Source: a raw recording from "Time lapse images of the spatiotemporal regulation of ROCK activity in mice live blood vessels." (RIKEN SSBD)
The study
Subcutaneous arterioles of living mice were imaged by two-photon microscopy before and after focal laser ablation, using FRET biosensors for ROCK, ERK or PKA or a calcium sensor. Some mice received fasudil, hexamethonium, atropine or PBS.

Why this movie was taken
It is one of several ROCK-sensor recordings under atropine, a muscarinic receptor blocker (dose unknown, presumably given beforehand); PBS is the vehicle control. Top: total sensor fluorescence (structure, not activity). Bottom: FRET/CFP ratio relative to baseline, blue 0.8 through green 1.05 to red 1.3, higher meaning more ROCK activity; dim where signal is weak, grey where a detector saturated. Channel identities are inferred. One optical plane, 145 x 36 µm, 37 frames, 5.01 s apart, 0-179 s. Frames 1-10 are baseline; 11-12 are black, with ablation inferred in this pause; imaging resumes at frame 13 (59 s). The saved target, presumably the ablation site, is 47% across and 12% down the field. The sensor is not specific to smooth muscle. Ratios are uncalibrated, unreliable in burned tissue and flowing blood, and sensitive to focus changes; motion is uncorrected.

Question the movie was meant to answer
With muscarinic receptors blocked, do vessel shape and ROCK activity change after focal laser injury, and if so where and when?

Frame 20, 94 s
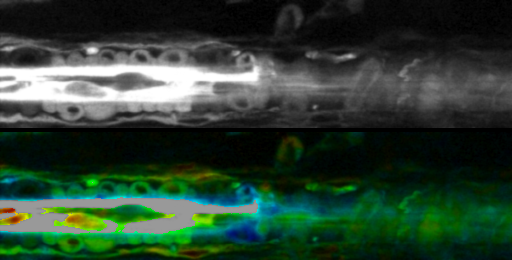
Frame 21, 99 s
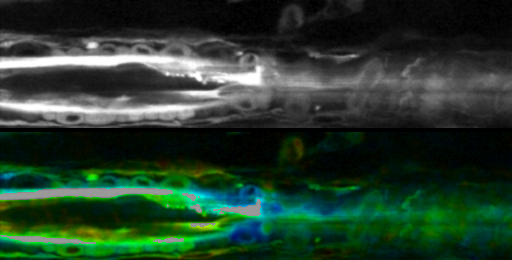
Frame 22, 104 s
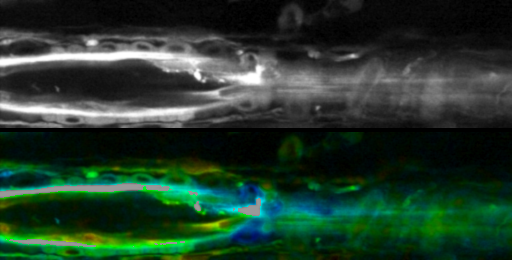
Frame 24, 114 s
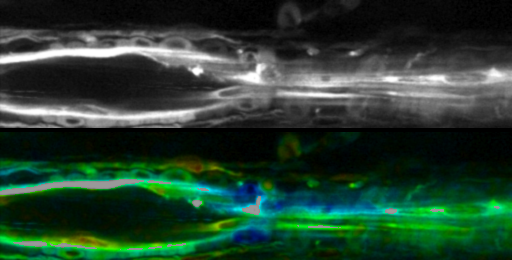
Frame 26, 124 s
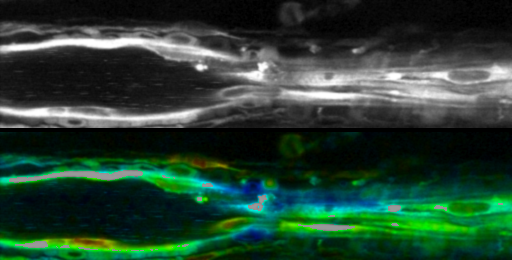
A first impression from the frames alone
The clamped arteriole reopens in two separate events, an abrupt pop behind the wound and a slow peel beyond it, after the muscle ratio has begun to fall. Seen: behind the wound the 9-10 µm endothelial core holds from 60 to 94 s, then parts within one frame to a tube about 16 µm wide (99 s). Beyond the wound no cleft is clear until 134-139 s, and that side exceeds 20 µm by 164 s. Muscle ratios behind the wound were already falling at 94 s and barely changed across the pop. Established: a collapsed vessel can have a critical opening pressure, where distension and falling wall stress feed on each other. Inference: slowly fading muscle force may cross an opening threshold set by pressure and by adhesion of folded endothelium, so a graded signal gives an all-or-none opening. The wound would separate two pressure domains. The onset of constriction was unseen, and depth changes affect the far side.

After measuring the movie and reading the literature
A clamped arteriole springs open beside a wound
After a laser wound, a small artery that had clamped shut stayed closed for at least 35 seconds and then sprang open along one side between two images five seconds apart, while the other side opened about 35 seconds later; why it did so was not tested.

The cause of this reopening cannot be tested here: pressure, flow direction, the vessel upstream, depth and calcium were not recorded. The one test available, whether the muscle ROCK ratio falls first, came out mixed.

What is seen is clear. After the wound the left segment is clamped, with a lumen gap of at most 1.1 µm for eight frames. Between 94 and 99 s it springs open to 9.5 µm, at 14 of 14 positions along the wall. Muscle cells on opposite walls move from 15.1 to 19.3 µm apart at both positions tracked. Nearby tissue and the right half hardly change (correlations 0.950 and 0.977, against 0.005 for the left), so a focus jump, splice or averaging cannot explain it. The jump is 41% of the recovery; the rest is gradual.

The new lumen is a pouch that ends at the wound. Separate cells lie in it at 119 s and flow streaks return at 124 s. I infer, without proof, that this side faces the inflow. The right side shows a gap only from 134 s. It widens unevenly, with its own largest step at 159-164 s in 7 of 18 positions, so 'slow peel' is too simple, and its earlier closure is uncertain because the plane grazed the muscle coat.

The proposed ROCK link is weak. Before the opening 4 of 6 tracked muscle cells fell in ratio and 2 of 6 rose. Across it, 2 of 6 fell by more than 0.02 and the others by 0.013 or less, with noise of 0.011-0.021 per cell and a 0.014 fall in a tissue patch. Wall bands changed by less than 0.005. So there was no large step in the signal, but small falls in single cells are not excluded.

The sharp opening is not a rule. One of five other movies repeats it clearly, though that vessel was not fully shut beforehand and its surroundings matched less well at that frame. One is intermediate, one begins as recording ends, and two are gradual. The left side opens first in 4 of 4 atropine movies and clearly in 0 of 2 PBS movies. These are too few, and vessel orientation is too uncertain, to credit the drug.

Threshold reopening of constricted arterioles is known (PMC12941644). What remains new is watching one wounded vessel do it in two separately timed segments. A sudden return of upstream pressure would look the same. The source paper was not found. A vivid example of a known instability, with an untested cause.

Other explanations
1. Upstream block, spasm or tissue pressure clears and pressure returns suddenly, with no local threshold needed. About 40% as main trigger. For: closed until a jump, with little band-ratio change. Against: none measured; upstream is outside the field. Untestable here.
2. Focus or depth change exposing an existing lumen. About 5% for the left; about 40% as a contributor to the late timing on the right (plane changes relative to that side at frame 23); possible contributor in 10e.
3. Endothelium or clot peeling apart. About 20% as contributor. For: ragged bright material at the pouch tip, frames 21-25. Against: adhesion not measured.
4. Rapid active relaxation by calcium or phosphatase not reported by this sensor. About 20%. No calcium signal. Small ratio falls across the opening in 2 of 6 cells leave room for some relaxation, or for a change in the cell section sampled.
These overlap and do not sum to 100.

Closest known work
Nearest: PMC12941644 (opened, passages read), review of critical closing pressure. Same: tone-dependent arteriolar closure as an abrupt, valve-like threshold, with reopening once pressure exceeds it, one bed after another, citing Burton's mechanics. Differs: whole vascular beds, no single injured arteriole, no ROCK readout. Left as new: the sight of it in a living wounded arteriole, with two segments either side of a wound reopening at different times.
PMC3908953 (opened, passages read): model of small-artery tone and structure; same: active wall mechanics; differs: long-term stability, not sudden reopening.
PMC9481242 (opened, one passage): two-photon arteriole control; same: laser injury with widespread constriction; differs: no reopening described there.
PMC11406265, PMC8395146, PMC4188025 (not opened; listings): related injury, spasm or imaging settings; no sudden reopening in the text shown.

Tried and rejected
Repeated frames and field-wide focus jump at 99 s: rejected. Core merely leaving the plane: rejected on the left by outward muscle movement. Averaging along the wall: rejected, 14 of 14 positions jump. Snap opening as a rule: rejected, 2 of 5 other movies gradual. ROCK fall before opening as a rule: not supported. My earlier wording that the ratio had no counterpart to the jump was too strong: 2 of 6 cells fell by >0.02. Endothelial ratio not used: saturated core (about 4,300-4,800 grey pixels, frames 13-20).
Processing: spatial smoothing and gamma could alter widths slightly but cannot make a one-frame jump. Sampling every 5 s means 'within one frame' is an upper limit on duration, not a measured speed. Ratios were decoded from display colour, not raw channels, and band ratios include endothelium and surroundings.

